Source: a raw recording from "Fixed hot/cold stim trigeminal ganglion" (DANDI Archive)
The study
Two-photon calcium imaging in larval zebrafish while flowing water is warmed and cooled in a fixed sequence, to study how neurons respond to heat and cold. The target is the trigeminal ganglion, which holds the head's somatosensory neurons; the study description also names the lateral hypothalamus.

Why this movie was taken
One of several planes from fish 53 (6 days post fertilisation, nac -/-; Elavl3-H2B:GCaMP6s), each with its own run; not selected for its content. Single panel, plane index 3, aimed at the trigeminal ganglion; neighbouring brain and ganglia may be in view, and no structure is labelled. Nuclear GCaMP6s brightens as calcium rises. The file name says 'vglut', possibly a second label. 198 frames, 0-1073 s, 5.4 s averaged per frame, so brief events are blurred; 0.434 µm pixels, field about 167 µm. Fixed contrast; no motion or bleaching correction. Sideways or depth shifts can mimic activity. Water: 25 °C at start, 19 by 78 s, 25-26 at 105-116 s, 31 at 163-174 s, 29 at 195 s, 34 at 223 s, about 32 at 252-318 s, 19 by 413 s, 18 at 498 s, 25-26 at 543-627 s, about 32 at 663-731 s, 24 by 869 s, 18-19 at 923-971 s, 29 at 1007-1023 s, 26 at 1052 s, 32 at the end.

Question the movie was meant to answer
Does fluorescence in these nuclei change with water temperature, and if so where, when, and during warming, cooling or steady periods?

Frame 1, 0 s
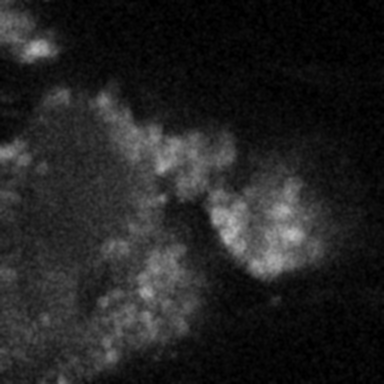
The trigeminal neurons carry warmth, cold, touch and irritation from the head skin to the brain. Each sends one axon branch to end freely in the skin and another into the hindbrain. In other larval zebrafish work, some trigeminal neurons fire more on heating and others on cooling, some following temperature itself and others its rate of change. Thermosensitive channels such as TRPV1 contribute to heat detection. Firing lets calcium enter the soma and spread into the nucleus, where H2B-anchored GCaMP6s reports it slowly and smoothly.

The compact, cup-shaped cluster of nuclei outside the brain is probably the trigeminal ganglion. A dark cleft separates it from the brain, and a looser chain of nuclei, perhaps part of the same ganglion or a neighbouring one, bridges toward the brain margin. Within the brain, packed nuclei surround a dim, nucleus-poor area, probably neuropil.

The water is at 25 °C, before the first cooling, so this frame is the baseline. Several nuclei along the ganglion's inner edge and in its outer half are already brighter than their neighbours. That could be ongoing activity, but differing reporter expression or focus would look the same. Only changes within individual nuclei as the water cools can reveal thermal responses.

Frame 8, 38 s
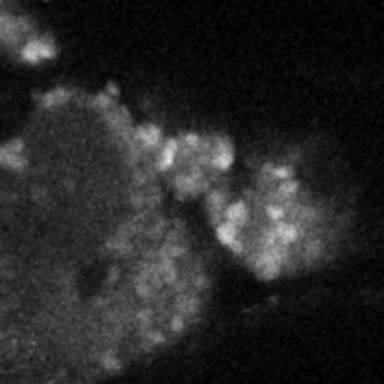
One trigeminal neuron may have begun firing late in this interval. A nucleus at the ganglion's free edge, on the side level with the bridging chain, is faint until 33 s and bright at 38 s, while most neighbours hold steady. Such isolated brightening suggests calcium entering one soma. The water has cooled only from 25 to about 23 °C, with the faster fall beginning at 30 s, so this could be a cell tuned to the start of cooling or a spontaneous burst; one event cannot tell them apart.

The earlier, wider change is harder to read as activity. Several chain nuclei brighten by 22 s and stay bright, including one at the end nearest the ganglion. Over the same seconds, a dark gap opens among the brain nuclei and their pattern is replaced, so the tissue probably moved in depth, bringing different nuclei into focus.

The 0 s frame is therefore a poor baseline; 22-33 s is a better reference for this plane, although slow cooling has already begun.

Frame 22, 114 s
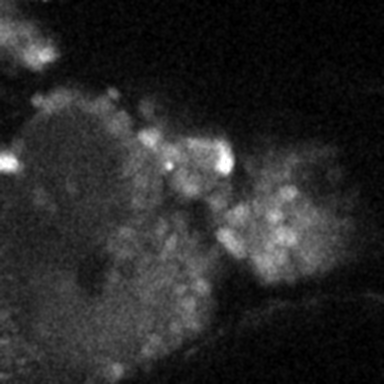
Several neurons raise their calcium as the water falls to 19 °C. One in the chain, at the end nearest the brain, flares by 60 s at about 21 °C, stays bright through 76 s and is dim by 87 s, while adjacent nuclei barely change. In the separate cluster beyond the brain margin, nuclei brighten from about 49 s, stay intense through 87 s and fade as the water rewarms past 22 °C. Cold-activated cells fit both patterns, the first brief and the second lasting as long as the cold, but one cooling episode cannot exclude chance.

Two or three ganglion neurons at the free edge probably respond too. The one that brightened at 38 s has mostly faded by 44 s. Nuclei there reappear by 65 s, peak at 71-76 s and are gone by 93 s. The rest of the ganglion and the brain nuclei look much as they did at 11-16 s, when these nuclei were almost invisible, so a change of focus explains them poorly.

At 114 s, with the water back at 25-26 °C, the chain's ganglion end and a nucleus across the neuropil become very bright. Their neurons may be responding to rewarming, but the nuclear pattern in brain and ganglion has also changed, so a depth shift may have revealed different cells.

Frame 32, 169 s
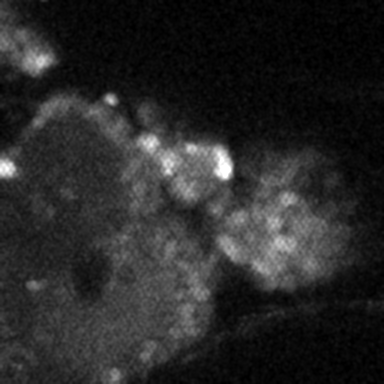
Warming from 25-26 °C to 31 °C probably activates a few neurons, on top of a large tissue movement. From 142 to 158 s, as the water climbs from about 26 to 30 °C, a ganglion nucleus at the free edge lights up within one frame, holds, and is gone by 163 s. In a separate run through the adjacent plane of this fish, a nucleus at the same edge flashed at the same point in the warming. A brief calcium rise at the onset of warming therefore fits better than focus, although one episode cannot rule out chance. Over the same seconds the bright nuclei at the chain's ganglion end and across the neuropil dim and a nucleus beside the dark brain gap vanishes; by 169 s these have reversed. Such distant cells switching together suggest the tissue moved in depth and back, so the 114 s brightening at the chain's ganglion end now looks more like a focus change.

Outside the compact ganglion, nuclei at the chain's brain-side end brighten from about 153 s, as does a small nucleus on the brain margin. Both are clearly brighter at 169 s than at 120-131 s, when brain and ganglion looked almost the same, so calcium is probably rising in them. No ganglion nucleus shows a comparable sustained rise.

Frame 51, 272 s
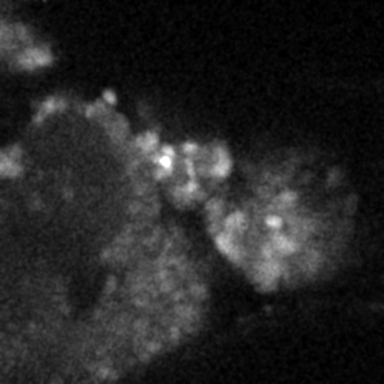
Two neurons now raise their calcium and keep it high in the heat. The one near the ganglion's centre changes little at 202 s, jumps at 212-223 s as the water reaches 33-34 °C, and remains bright while the water holds near 32 °C. At 212 s an adjacent nucleus brightens with it for a single frame, so part of that peak may be focus. At 240 s, however, the tissue partly returns to its 169 s depth and the central nucleus is still much brighter than it was then. The sustained signal could reflect continued firing or slow nuclear calcium clearance; one heating step cannot separate heat sensitivity from spontaneous activity.

The second neuron lies at the chain's brain-side end. Its nucleus climbs from 153 s, is intense by 202 s and stays so to 272 s, with only a slight dip at 240 s. At that dip it is still far brighter than at 120 s, when the plane was similar and the water at 25 °C, so it is at least as good a warm-activated candidate. The chain's ganglion-end nuclei instead follow the dark brain gap and skin-like line, as depth movement would produce.

A nucleus in the outer half of the ganglion flashes at 180 s and fades within about 10 s, probably a brief spontaneous burst. The small brain-margin nucleus holds its warm level without a clear further rise.

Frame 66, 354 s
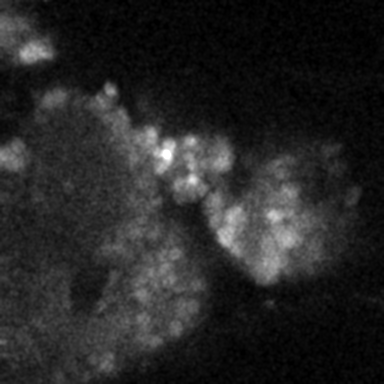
One neuron at the chain's brain-side end probably fired as cooling resumed. Its nucleus is modest through 332 s, flares at 338 s, peaks at 343 s and is back to its earlier level by 354 s, while the warm-active chain nucleus beside it stays intense. The flare lies where the chain flared in the first cooling, so this is probably the same cell. The water is only down from 32 to about 29-30 °C, far above the earlier 21 °C, which suggests sensitivity to cooling rather than to cold itself.

A ganglion nucleus near the free edge brightens modestly from about 327 s and peaks at 343 s, at the site that lit up in the first cooling. The rest of the ganglion looks as it did at 305-321 s, so a small calcium rise is likely.

The central ganglion neuron stays bright through the steady warmth and until 349 s, consistent with sustained firing, apart from a brief dip near 300 s. At 354 s, as the water passes below 28 °C, it drops while the adjacent nucleus holds its brightness, a first sign that cooling may quiet it.

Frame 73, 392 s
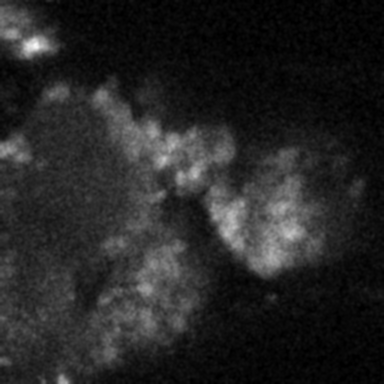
Cooling now coincides with falling signal in two cells that were bright in warm water. The brightest chain neuron, toward the brain, starts to fade at about 359-365 s and is close to its neighbours by 381 s. A gradual fall suits slow nuclear calcium clearance after firing drops. It occupies the place of the chain cell that brightened during the hot step, so it is probably warm-activated. Its fading is well under way by 370 s, before the brain gap narrows markedly, which makes depth movement a less complete explanation.

The central ganglion neuron, already lower at 354 s, sinks further by 370 s and has lost its distinct peak by 381 s, while the adjacent nucleus keeps its brightness. At 359 s brain and ganglion still look as they did at 332-338 s, when this nucleus was much brighter, so cooling probably quiets it.

The cluster beyond the brain margin does the opposite. Its nuclei brighten from about 370 s as the water passes 25 °C and are intense by 392 s at 22 °C, as in the first cooling. It is dimmer in similar views at 25 °C, so a repeated cold-driven calcium rise is likely. Within the ganglion, the free-edge nuclei remain only modestly raised.

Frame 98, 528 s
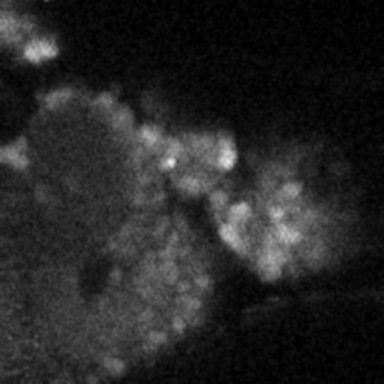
Cold keeps one group of neurons active through this interval while the tissue drifts. The cluster beyond the brain margin is intense from about 400 s, stays so for some 100 s at 18-19 °C, and fades by 523-534 s as the water passes 22-24 °C. It also brightened in the first cooling, so a cold-sustained calcium rise fits well.

The chain neuron nearest the brain fires again near the end of cooling: its nucleus brightens from 409 s, peaks at 419-425 s just after the water reaches 19 °C, and has faded by 436 s. It lies where the chain flared in both earlier episodes, and it falls silent although the cold persists, which supports sensitivity to cooling. Free-edge ganglion nuclei are modestly raised at 403-430 s and fade by about 447 s, a weaker version of their first cold response.

Slow movement in depth explains the wider change. From 436 to 485 s the paired nuclei on the chain's cleft side blur away, ganglion nuclei separate into distinct peaks, and the dark brain gap rounds as a skin-like line appears. The chain's ganglion end brightens from about 436-458 s, before rewarming begins after 498 s, which further weakens its 114 s brightening as a warming response.

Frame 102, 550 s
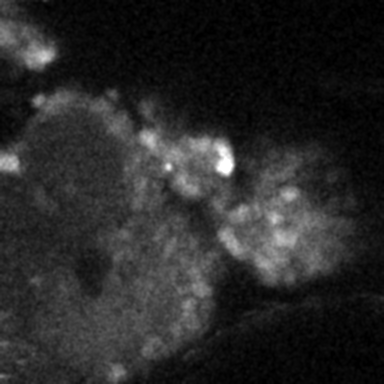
One chain neuron probably fired as the water finished warming to 25-26 °C. Its nucleus, on the cleft side at the brain-side end, is inconspicuous at 534 s, flares at 539 s, has partly faded by 545 s and nearly matches its surroundings by 550 s. The small bright nucleus beside it stays steady, so a calcium rise in one cell fits better than a focus change. The brief response suggests sensitivity to warming rather than to the temperature reached, but a single flare could be spontaneous.

The chain's ganglion end brightens more gradually and is most intense at 550 s. It was also very bright during the first rewarming at 114 s, which partly restores it as a warming candidate. However, the nucleus across the neuropil brightens with it again, while the brain gap enlarges and the skin-like line extends. Tissue returning to a similar depth therefore remains a strong alternative.

No ganglion nucleus shows a clear rise; its inner-edge nuclei fade, probably with this drift.

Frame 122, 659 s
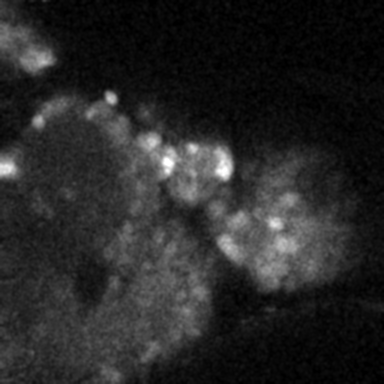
The central ganglion neuron has probably responded to heat again, a strong case for a warm-activated ganglion cell. Its nucleus stays modest while the water holds at 25-26 °C, stands out by 643 s as the water passes 29 °C, and remains bright at 659 s. The adjacent nucleus shows no matching rise, and brain and ganglion look alike at 615-621 s and 643 s, so focus explains little of it. It occupies the same place as the cell from the first hot step, and repetition makes chance firing less likely. Heat-gated channels could drive this calcium rise, but the movie cannot identify them.

The warm-active neuron at the chain's brain-side end responds too. Its nucleus reappears beside the small bright nucleus by 605 s, before this warming, probably through drift. It then climbs steeply from 643 to 659 s, becoming far brighter than at 599 s, when the plane was similar, so calcium is probably rising with the heat as it did before.

The chain's ganglion end and the nucleus across the neuropil dim together by 643 s and recover together by 659 s. That weakens the chain end as a warming candidate and favours depth movement.

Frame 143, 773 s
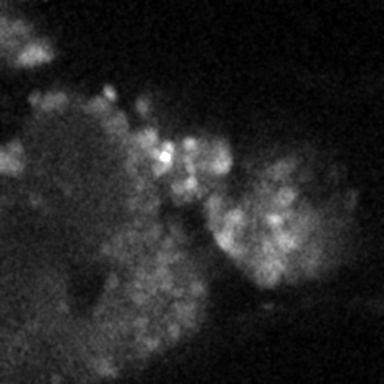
The central ganglion neuron probably kept its calcium high through the steady warmth and begins to lose it as cooling resumes. Its nucleus stands out from 697 to 752 s and is slightly lower at 757-773 s, as the water slips from 31 to about 29 °C, while nuclei along the ganglion's inner edge stay bright. A loss at similar temperatures followed the first hot period, which supports a warm-sustained response, though so far the decline is small. Its dip at 670-686 s is different: the whole ganglion blurs then, so focus explains it better.

Free-edge ganglion neurons flash briefly at 670 s and again at 686 s in steady 32 °C water. They were dimmer in similar views earlier, so these are probably short bursts, and they show that this edge is not active only in cooling.

The warm-active neuron at the chain's brain-side end is intense through the whole period and still at 773 s, as warm-sustained firing would predict. The chain's ganglion end fades from 719 s, as does the nucleus across the neuropil, while a row of mid-chain nuclei appears. Depth movement again fits these joint changes better than warm- or cold-driven firing.

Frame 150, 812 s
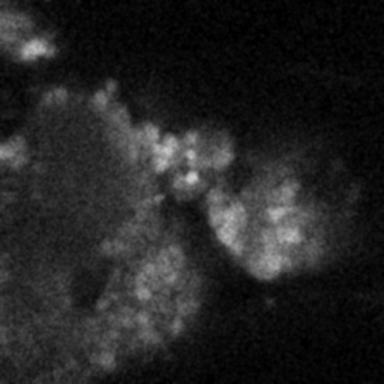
Both warm-active neurons lost calcium as the water cooled from its warm plateau. The central ganglion neuron falls first, between 773 and 784 s at 29-28 °C, to the level of the adjacent nucleus, and does not recover by 812 s. The brightest neuron at the chain's brain-side end weakens only slightly by 784 s, drops more clearly by 795 s and is close to its neighbours by 812 s, while the nucleus on the cleft side stays bright. Both cells faded in this order in the previous cooling, so the repeat supports warm-sustained firing, with slow nuclear calcium clearance stretching the decline.

Free-edge ganglion nuclei brighten at 779-784 s, just as cooling takes hold, and are dim at 790 s although brain and ganglion hardly change between 784 and 790 s. That makes a short calcium rise more likely than focus, and they also brightened near 29 °C in the previous cooling. The chain neuron that flared in earlier coolings brightens slightly, for one frame, at 806 s.

Depth movement remains a partial explanation for the rest: the small brain-margin nucleus fades and the brain nuclei form a different pattern by 801 s.

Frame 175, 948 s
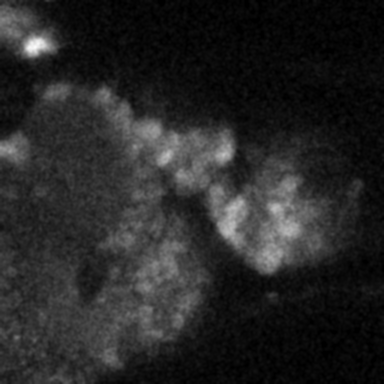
One neuron near the chain's brain-side end probably fired as the water approached its coldest. Its nucleus blends with its neighbours at 882 s, brightens from about 899 s, peaks at 910-915 s near 20 °C, is weaker at 926 s and has merged back by 948 s, although the water stays at 18-19 °C. Calcium that falls while the cold persists suggests sensitivity to cooling rather than to cold itself. It lies where this end flared in the earlier coolings, so this is probably one cell firing repeatedly.

The cluster beyond the brain margin intensifies from about 899 s at 21 °C and stays bright through the cold. It did the same in both earlier cold periods, while similar views in 24-25 °C water show it much dimmer. Repetition and lasting signal make these the most convincing cold-activated cells in the field.

The cleft-side chain nucleus fades by 882 s as the ganglion end strengthens, repeating the earlier cold-period pattern; temperature-linked depth drift remains likely. Ganglion nuclei sharpen, but the free-edge nuclei that lit up in the first cooling stay dim this time, so their cold response is not reliable in this plane.

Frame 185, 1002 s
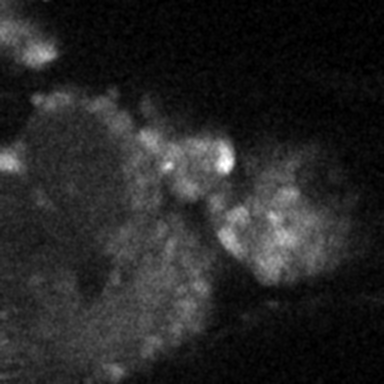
One neuron on the chain's cleft side probably fired a short burst during the steady cold. Its nucleus is inconspicuous at 948 s, flares at 959-964 s and is nearly gone by 975 s, while neighbouring nuclei and the brain pattern hold still. A calcium rise in one cell explains this better than movement. Because water stays at 18-19 °C through 971 s, spontaneous firing is the likeliest cause, and this warns against reading earlier single flares as thermal.

The cold-active cluster beyond the brain margin begins to weaken at 980 s and is clearly dimmer by 986-991 s, as the water rises from 20 to about 24 °C. The tissue is already sliding sideways, but its nuclear pattern at 986 s still resembles the cooling at 899 s, when the cluster was brighter. A fall in calcium with rewarming, as after both earlier cold periods, is the better reading.

By 1002 s, with water near 28 °C, the chain's ganglion end becomes very bright for a third rewarming. The nucleus across the neuropil brightens with it again, and brain and ganglion shift by a few micrometres as their nuclear patterns change. Warming and depth movement therefore remain inseparable. No ganglion nucleus shows a clear warming response yet.

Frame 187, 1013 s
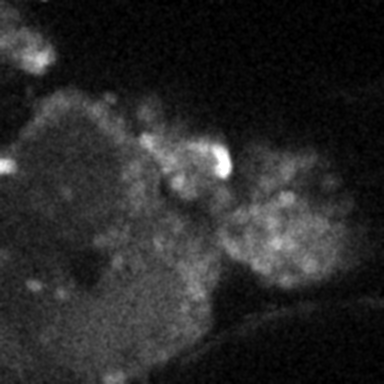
Tissue moving steadily in depth probably still drives most of this change, with the water at about 29 °C. Between 1002 and 1013 s, ganglion nuclei along the inner edge dim while others emerge near the outer margin. The small bright chain nucleus disappears, two nuclei appear beside the rounding brain gap, and the skin-like line lengthens. Unrelated tissues changing in step fit a new optical plane better than coordinated firing. The mount or the fish may be shifting as the water warms.

The chain's ganglion end brightens at each step, and its bright area extends along the edge. Warming may be adding calcium there, but the nucleus across the neuropil intensifies with it, as in earlier rewarmings, so repetition alone does not separate heat response from temperature-linked drift.

A nucleus near the ganglion's centre becomes more distinct by 1008 s but gains little brightness. It may be the warm-sustained candidate, yet its surroundings are changing too, so this is not a clear third response.

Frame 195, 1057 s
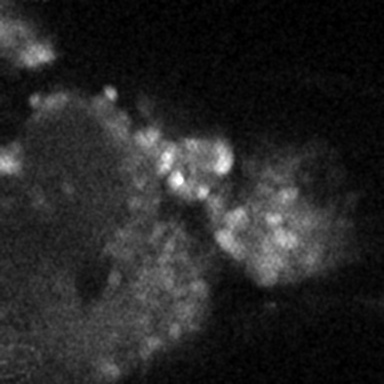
The tissue has probably moved to another depth again, and this explains more of the change than thermally driven firing. Water holds at 29 °C until about 1023 s and then cools slowly, while neurons in the chain and ganglion change little through 1035 s. By 1051 s, with water at 26 °C, inner-edge ganglion nuclei and several chain nuclei emerge together, the dark brain gap lengthens and the skin-like line fades.

The chain's ganglion end stays intense through 1040 s, then weakens by 1057 s as the nucleus across the neuropil also dims. Calcium may have fallen with the temperature dip, but the shared change again favours depth movement. The small brain-margin nucleus reappears from 1040 s with this shift, while the water cools, so this rise is probably focus.

One cleft-side chain neuron is different. It is moderately bright at 1019-1035 s and flares at 1051-1057 s, far above its level at 621-637 s, when brain and ganglion looked much the same. It lies where a chain neuron flared at 539 s, also near 25 °C, so it probably fired again, although its neighbours sharpen too. Ganglion nuclei near the centre become distinct in the place of the warm-sustained cell, but no more so than their neighbours, so its third response remains unconfirmed.

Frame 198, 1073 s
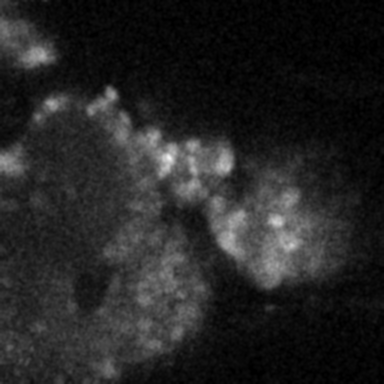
The central ganglion neuron has not yet shown a third response as the water climbs from 26 to 32 °C. Its nucleus looks more distinct at 1073 s than at 1057 s, but mainly because the inner-edge nuclei weaken; its own brightness is almost unchanged and well below its level in both hot periods. It is a little brighter than in similar views at 855-871 s in 24-25 °C water, so a rise may be starting, and the recording ends before this can be tested.

In the chain, the bright cleft-side nucleus and a smaller one nearer the ganglion both vanish by 1062 s, and a mid-chain column emerges by 1073 s. Other chain flares here took two or three frames to fade, so the tissue probably also moved these cells out of focus. The ganglion end and the nucleus across the neuropil dim together despite warming, again favouring depth movement.

Overall, the central ganglion neuron and one chain neuron remain the best warm-sustained candidates, each with two responses. The cluster beyond the brain margin was active in all three cold periods. Free-edge ganglion neurons responded clearly to the first cooling and more weakly during later ones.

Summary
Trigeminal neurons carry temperature, touch and irritation from the head skin to the hindbrain. When they fire, calcium reaches the nucleus, where GCaMP6s reports it and fades slowly. In the probable ganglion, one central neuron brightened as water reached 33-34 °C (212 s), mostly stayed bright near 32 °C and fell at 349-370 s as the water cooled; it stood out again from 643 to 752 s and fell at 773-784 s. One neuron at the chain's brain-side end did the same, fading at 359-381 and 784-812 s. Free-edge ganglion neurons lit up at 65-82 s in the first cooling and more weakly near 343, 403-430 and 779-784 s. Another brain-side chain neuron flared at 60-82, 338-343, 409-430 and 899-926 s, each time during or just after cooling. The cluster beyond the brain margin stayed bright through all three cold periods. Throughout, the tissue slid sideways by up to 7 µm and moved in depth, which probably explains the chain's ganglion-end brightening on rewarming, because a nucleus across the neuropil usually changed with it.

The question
Yes, in a minority of nuclei; most large changes are movement. When frames with similar brain patterns are compared, the central ganglion nucleus and the warm-active chain nucleus are brighter in water above 29.5 °C than below 26 °C, while a nucleus beside the central one and the chain's ganglion end are not. Both rise on warming, persist in steady warmth and fall on cooling. The small brain-margin nucleus is also brighter in the warmth, less consistently. The cluster beyond the brain margin rises as water cools past about 25-21 °C, persists in steady cold and falls on rewarming. One chain neuron responds transiently to cooling and then fades in steady cold. Free-edge ganglion neurons respond clearly to the first cooling, weakly to the second and not to the last fall to 18 °C; one also flashed at warming onset (142-158 s) and others in steady warmth (670, 686 s). Single flares in steady cold (959-964 s) or warmth (180 s) show that spontaneous firing also occurs. At 1073 s the central neuron had no clear third response.

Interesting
1. The whole field slides with water temperature. Sideways position follows temperature closely (correlation about -0.96, range about 7 µm), and three other planes of this fish moved similarly, while a plane from another fish moved by less than 3 µm. The mount or the fish's posture is a likelier cause than optics alone. Depth does not simply follow temperature: the 1073 s pattern, near 32 °C, best matches 855-877 s at 24-25 °C. High confidence for the sliding; volumetric imaging with a calcium-independent nuclear label and embedded beads would find the cause.

2. The cluster beyond the brain margin holds cold-sustained cells. It brightened from about 49, 370 and 899 s, stayed bright in cold and faded within tens of seconds of rewarming, and two other planes of this fish repeat this. High confidence in the response, none in the cluster's identity. Anatomical registration and graded cold steps would show what it is and whether it senses cold itself.

3. Thermal types may be partly sorted in the ganglion and intermingled in the chain. Cooling-responsive ganglion cells lie at the free edge, where another plane of this fish shows many nuclei bright in cold, and the warm-sustained cell lies near the centre. In the chain, a warm-sustained and a cooling-transient neuron sit about 10 µm apart. Moderate confidence; repeated ramps and holds, followed by single-cell tracing to skin and hindbrain, could establish their tuning and whether the chain is trigeminal.

